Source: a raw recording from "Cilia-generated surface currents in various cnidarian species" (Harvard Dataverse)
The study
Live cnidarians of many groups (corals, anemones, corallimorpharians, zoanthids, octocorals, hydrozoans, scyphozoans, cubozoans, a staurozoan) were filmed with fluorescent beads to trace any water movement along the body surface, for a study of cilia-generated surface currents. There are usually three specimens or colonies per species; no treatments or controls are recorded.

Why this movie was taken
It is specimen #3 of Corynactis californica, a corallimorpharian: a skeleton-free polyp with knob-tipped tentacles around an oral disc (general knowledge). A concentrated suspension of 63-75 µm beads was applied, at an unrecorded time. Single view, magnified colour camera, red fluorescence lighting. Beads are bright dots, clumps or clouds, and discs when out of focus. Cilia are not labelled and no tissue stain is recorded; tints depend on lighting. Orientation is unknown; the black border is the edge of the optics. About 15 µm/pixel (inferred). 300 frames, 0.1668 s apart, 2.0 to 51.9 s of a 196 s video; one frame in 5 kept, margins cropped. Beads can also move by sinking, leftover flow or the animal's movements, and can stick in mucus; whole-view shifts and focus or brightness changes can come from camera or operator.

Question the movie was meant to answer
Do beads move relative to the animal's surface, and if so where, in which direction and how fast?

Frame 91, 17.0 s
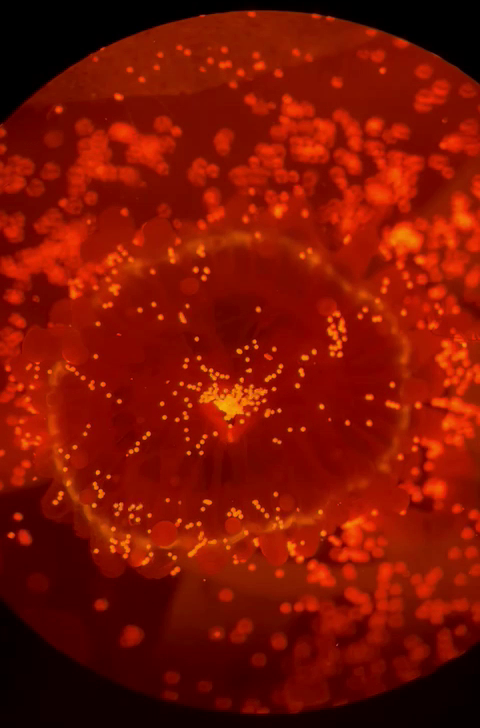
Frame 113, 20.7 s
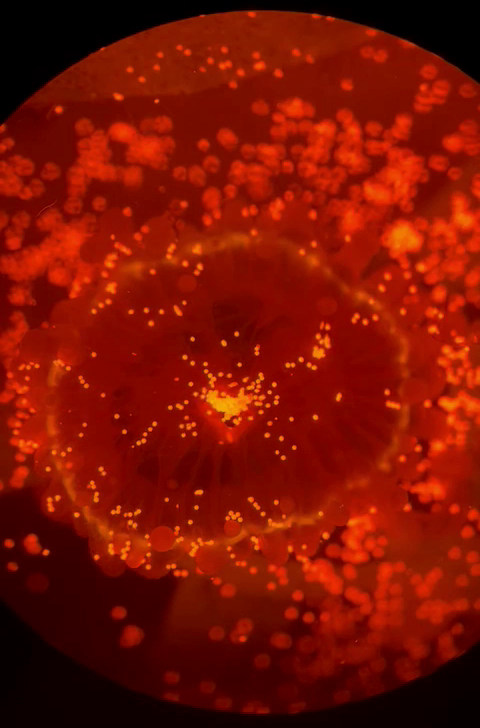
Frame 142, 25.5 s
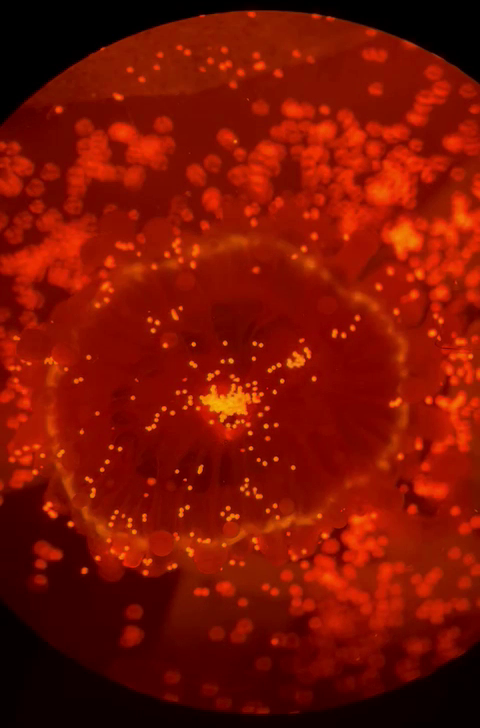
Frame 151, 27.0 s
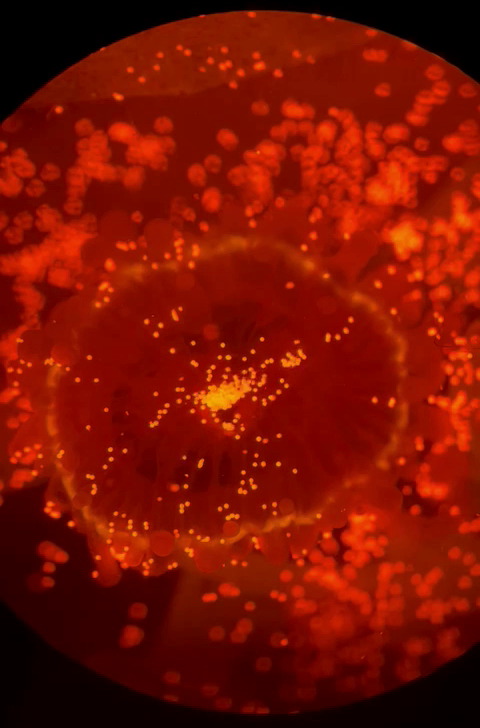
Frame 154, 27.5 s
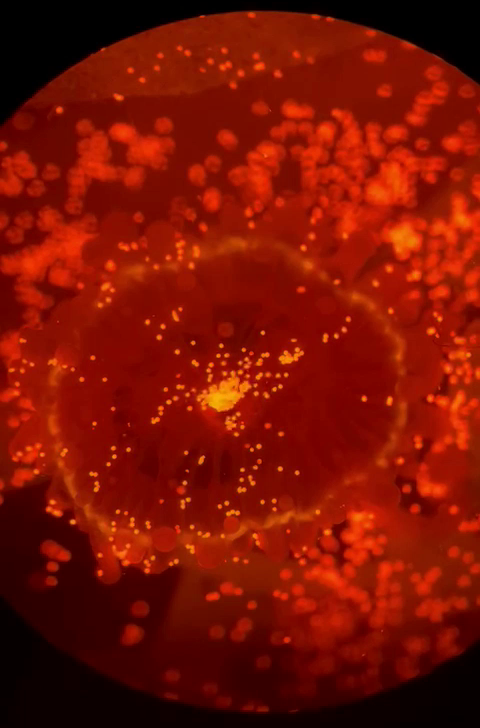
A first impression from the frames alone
Surface transport reverses on one sector of the same disc, from outward clearing to inward delivery. Seen: beads in this sector move outward at about 0.03-0.05 mm/s (inferred scale) until about 17 s, slow by 20 s, stop by 23-25 s and then move weakly inward. A touching pair was followed through the turn. The opposite side moves inward throughout. Inference: cilia in one sector may change their effective stroke or engage a different mucus layer, as a switch from cleaning to feeding would. Some anemones are reported to reverse ciliary transport locally, but I do not know of this being shown here. A disc turning from domed to cupped, or fading delivery flow, would look similar.

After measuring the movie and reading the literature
Beads on an anemone-like polyp turn around
On the mouth disc of one small coral relative, beads drifting towards the rim of one sector slow, turn around over a few seconds and travel back towards the mouth, even after subtracting the movement of the skin beneath them; whether the cilia changed direction was not tested and cannot be seen in the movie.

The movie cannot test why the beads turn: there is no view of cilia, no side view, no ciliary arrest and no separate tracer of the water. What it shows is the turn itself, in one sector of one specimen.

A Corynactis polyp dusted with beads must either clear them off its rim or carry them to its mouth. On the lower part of this disc it does first one and then the other. Relative to the skin, 53 of 59 tracks moved outward at 4-7 s and 3 of 23 at 23-25 s. Median speed went from +34 to -40 um/s, crossing zero at 19-21 s. Twenty-two tracks were followed through the turn, median 18.8 s, and kymographs show it. Scale is inferred. Camera motion is negligible, and a body twitch at 27 s comes too late.

The first report needs changes. Beads do not stall at 23-25 s; they then move briskly inward, and weaken only after the twitch, to -4 [-25,0] um/s. Left regions also shift inward, some earlier, less securely. Part of the early 'clearing' is the skin moving outward. The upper right does stay inward. By a strict fixed-place test, only 4 of 21 patches flip, one the other way.

The reading I favour (about 45%) is an inward current unmasked as an outward influence faded. The published study classes the species as transporting towards the mouth; all three specimens start most outward; and skin movement fades over the same seconds. Against it, the upper-right current did not slow at the turn, and beads beyond the margin kept going outward. A local ciliary or mucus switch (about 30%) fits those facts, and the rise in neighbouring beads moving oppositely around the turn, although such pairs also occur before and after. Settling on a changing slope (about 20%) stays open because a top view hides slope and the beads were allowed to settle at up to about 167 um/s.

Specimen 1 shows out-to-in flips in 4 of 17 patches, amid recirculation and one opposite flip; specimen 2 shows 0 of 7, with few beads. That supports no claim about the species.

The nearest paper opened, PMC13111671, describes simultaneous inward and outward domains. What remains new is a change in time at a fixed place. Searches found no printed case on an anthozoan disc; older reports of reversal in anemones are unchecked leads from memory. A side view, suspended tracers and ciliary arrest would decide it.

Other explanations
R1. Local change of ciliary stroke or mucus layer (first reader), about 30%. FOR: turn survives tissue subtraction; ten beads turn within 3 s; close pairs moving oppositely rise from 2 of 125 and 6 of 124 (15.3, 17.0 s) to 14 of 75 and 14 of 85 (18.7, 20.3 s); flow beyond the margin does not turn. AGAINST: opposed pairs also occur before (12 of 148 at 13.7 s) and after (11 of 100 at 27 s); cilia unseen; no stimulus recorded; gradual decline; tissue motion changes at the same time; specimen 2 gives 0 of 7.
R2. Disc slope changes and settling beads slide the other way, about 20%. FOR: beads 1.090 g/cm3, allowed to settle below 1 cm/min (about 167 um/s); inner tissue approached a nearly stationary margin before the turn. AGAINST: bead blur unchanged (1.57-1.64 px, 2-27 s), a coarse height gauge; tissue at (180,495) still moved outward at 23-25 s while beads in general went in.
R3. Carriage by tissue alone, <3%.
R4. Camera or tracking error, <2%.
R5. The 27 s twitch as trigger: excluded, about 8 s too late.

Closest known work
NEAREST OPENED: PMC13111671 (passages), same archive and species. Same: inward and outward domains on one disc. Left as new: the direction changing in time at a fixed place, seen as single beads turning; not its cause.
PMC7017327 (opened, keyword passages): review stating stroke reversals were observed in ctenophores and some deuterostomes; nothing on an anthozoan disc in those passages.
PMC13319206 (opened, keyword passages): black corals; cilia carry particles to the mouth, particles sometimes ejected, bidirectional internal flow, vanadate arrest; no temporal reversal on a disc in those passages.
PMC13245902 (search abstract only): ciliary arrest with contraction in Acropora larvae; arrest, not reversal.
Leads from memory, NOT checked: older work on reversal of ciliary or mucus flow in sea anemones (Metridium lips, Calliactis pharynx) and coral accounts (Yonge; Lewis and Price). If right, anthozoan reversal is a known kind.

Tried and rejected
Camera drift, duplicate frames and the 27 s twitch as causes. Tissue carriage alone. Changed sampling of location.
PROJECTION, AVERAGING, EXCERPT: projection from a single top view scales speed but cannot by itself flip the sign of a track; it does hide slope changes, so R2 stays open. Averaging is not the source, since single beads turn; radial velocity uses a fixed mouth point, a small error at r about 100 px. One frame in 5 is kept, but 50 um/s is about 0.6 px per kept frame, so no aliasing. The excerpt covers 50 of 196 s: whether it turns again is unknown.
Margin tracking failed at some angles (90, 105, 120, 330 deg); those values were not used. Sector boundaries were chosen after seeing the tracks. Searches on ciliary reversal in anemones and corals gave no anthozoan disc case; searches are used up. Not done: rest of the video, single beads against clumps, suspended beads above the disc.

